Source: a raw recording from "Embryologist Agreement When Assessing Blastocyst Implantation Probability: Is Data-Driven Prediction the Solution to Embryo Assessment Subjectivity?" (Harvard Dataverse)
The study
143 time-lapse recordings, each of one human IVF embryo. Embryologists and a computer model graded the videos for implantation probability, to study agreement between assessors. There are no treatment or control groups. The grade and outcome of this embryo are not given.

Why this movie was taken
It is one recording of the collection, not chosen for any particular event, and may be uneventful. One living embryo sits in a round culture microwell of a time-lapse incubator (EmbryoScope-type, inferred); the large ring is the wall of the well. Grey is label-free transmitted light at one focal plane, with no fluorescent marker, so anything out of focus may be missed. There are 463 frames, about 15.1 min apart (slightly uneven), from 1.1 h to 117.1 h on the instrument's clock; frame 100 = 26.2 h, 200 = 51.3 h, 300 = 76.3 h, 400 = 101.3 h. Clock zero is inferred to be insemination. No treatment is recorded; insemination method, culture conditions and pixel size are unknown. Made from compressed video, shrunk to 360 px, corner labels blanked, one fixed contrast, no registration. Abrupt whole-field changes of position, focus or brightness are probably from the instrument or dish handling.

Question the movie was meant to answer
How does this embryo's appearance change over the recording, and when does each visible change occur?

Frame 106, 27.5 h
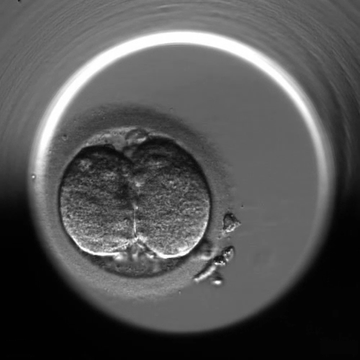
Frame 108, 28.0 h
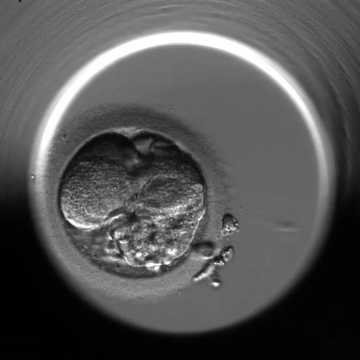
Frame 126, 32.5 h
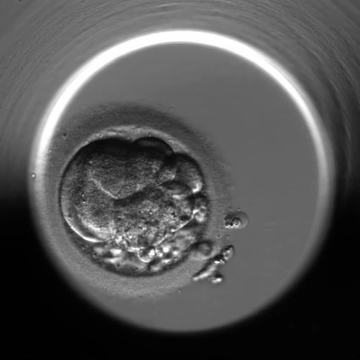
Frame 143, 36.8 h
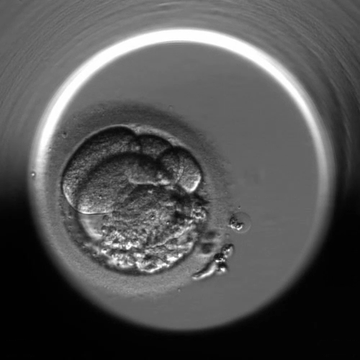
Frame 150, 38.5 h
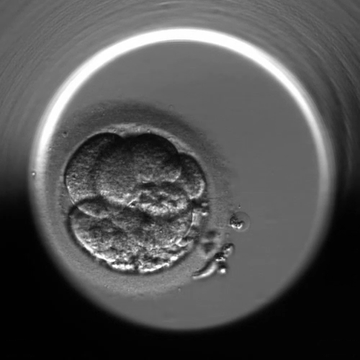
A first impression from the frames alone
Violent blebbing recurs on one side of the embryo at successive division-like steps while the sister side stays smooth. Seen: the first furrow cuts in from one side at 27.2 h. By 28.0 h one cell is a lumpy vesicular mass while its sister stays smooth. The rough region becomes vesicular again near 38.3 h and at 42.8-44.0 h, each time with abrupt repartitioning. By 44.0 h a boundary separates a rounder central compartment from the vesicular patch, and by 50.8 h a small clear rounded cell stands there. Established: blebs form when actomyosin pressure detaches membrane from a weak cortex, often around cytokinesis. Inference: one lineage may have inherited a weak cortex, a spindle fault or abnormal chromosomes and bleb at each division. This also makes the 42.8-44.0 h episode more like an asynchronous blebbing division than collapse.

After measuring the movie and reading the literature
One early embryo cell fragments after dividing
In this one human embryo, one daughter cell became lumpy and shed fragments just after the first division while its sister stayed smooth, and lumpiness returned on that side later; this looks like ordinary fragmentation, and a permanently faulty cell line is not shown.

What could not be tested comes first: with one focal plane and no nuclear or cortical marker, neither shared lineage between episodes nor any mechanism can be shown. Everything below concerns one embryo.

The first episode is real. A furrow enters at 27.2 h and two smooth, similar cells stand side by side at 27.5 h. Within one or two frames the right cell breaks into lumps along its lower edge; by 28.0 h it carries a vesicular mass while the sister stays smooth in the same plane. Against the same spot in the undivided zygote, the mass is 2.6 times as lumpy (2.2-3.0 over nine disc positions) and the sister 0.8 (0.5-1.3), a separation that holds in three bands. The field does not move in these frames.

Recurrence at each division holds less well: one of three episodes is firm. At 38.3 h a lumpy patch (3.0 times) appears as a granular cell seems to divide. At 41-44 h the right cell is lumpy before a rounder compartment and a vesicular patch separate. But lumpiness stays high between divisions, and the third rise begins about two hours before the repartition. Moving old fragments, or cells overlapping in depth, could produce some of this: one plane projects overlapping outlines together, and compression and shrinking blur fine edges. That could hardly make one sister rough at 28 h beside a sharp smooth one.

One-sidedness does not last in any proven way. By 30.2 h a smooth cell stands where part of the rough half was. The granular cell is near zygote level at 37.5 h. Round bodies appear among the formerly smooth upper cells at 57.5-58.3 h. One measurement goes against me: the lower-left daughter looks smooth-edged at 39-41 h but measures 1.8-3.4, so its smoothing is visual only. A lineage fault is therefore neither shown nor excluded. Division rather than collapse at 42.8-44.0 h is plausible, not proven.

None of three other movies repeats the full pattern; one blebs widely at first cleavage and two are mildly rough in one daughter.

The simplest account is ordinary blastomere fragmentation, perhaps with irregular cleavage. PMC4831697 names exactly this: a daughter cell turning into several fragments after division. Reviews describe transient and lasting bleb-like fragments within one embryo and links to mitotic error (PMC11092204; PMC10875028), and a fragmented embryo has reached blastocyst and birth (PMC6077517). What remains is a single-embryo description of same-side return. The record does not mention it; the source paper was not available.

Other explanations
1. Inherited weak cortex or chromosome fault in one lineage that blebs at each division (about 10%). For: roughness at 28, 38 and 43 h lies on the same side; the lower-left daughter still measures 1.8-3.4 at 40-41 h. Against: a smooth cell by 30 h where the rough half was; granular cell near zygote level at 37.5 h; third rise before the repartition; bodies among the upper cells at 57.5-58.3 h. Lineage could not be traced.
2. Multipolar or direct cleavage as the primary fault, blebbing secondary (about 40%, overlaps the best explanation). For: about three large compartments by 30-33 h. Against: clean two-cell stage at 27.5 h; overlap in depth.
3. Later 'recurrence' mainly old fragments moved by dividing neighbours or passing through focus (about 40% for the 38 and 43 h episodes). For: fragments persist; at 38 h motion is as large on the smooth side (22 against 16). Against: the lumps at 149-150 and 162-168 appear inside a cell outline, though projection could give that.
4. Optical, compression or handling artefact alone (under 3% for 28 h; higher for later episodes through focus and overlap).

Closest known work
NEAREST: PMC4831697 (opened): 799 embryos in time-lapse; defines fragmentation as a daughter blastomere turning into several fragments after division, and direct cleavage as one cell giving three or more. Same event class. Left as new: only the description of lumpiness returning on the same side at 38 and 41-44 h in one embryo, which the passages read do not address; lineage unproven.
PMC11092204 (review, opened): cites Antczak and Van Blerkom on dynamic 'bleb-elaborations', definitive and transient, both often in one embryo at different stages; and Chavez et al. linking mitotic errors to fragmentation after first cytokinesis. Covers recurrence at several stages; not sister smoothness.
PMC10875028 (review, opened): fragments during or after multipolar divisions may hold chromosomes. Same proposed mechanism; untestable here.
PMC6077517 (opened): heavily fragmented embryo reached blastocyst and live birth. Same course to blastocyst; no lineages.
PMC9643329 (passages read): first mitosis error-prone; clinical embryos dividing into three or more cells; no bleb account found.
PMC6396419: tried, not available.

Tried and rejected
Sector texture as bleb score: shading already gives the lower right about twice the texture (18-20 against 9-11) in the round zygote; replaced by brightness-normalised discs against the same zygote disc, checked by shifting discs and changing the band. Quadrant max/min ratio across movies: highest in undivided zygotes because of the illumination gradient, so no numeric comparison between movies is claimed. Frame difference: peaks on both sides at each division, so it times motion but does not locate blebbing. Searches for recurrent lineage-restricted blebbing found no such description; they cover titles and abstracts of open papers only.

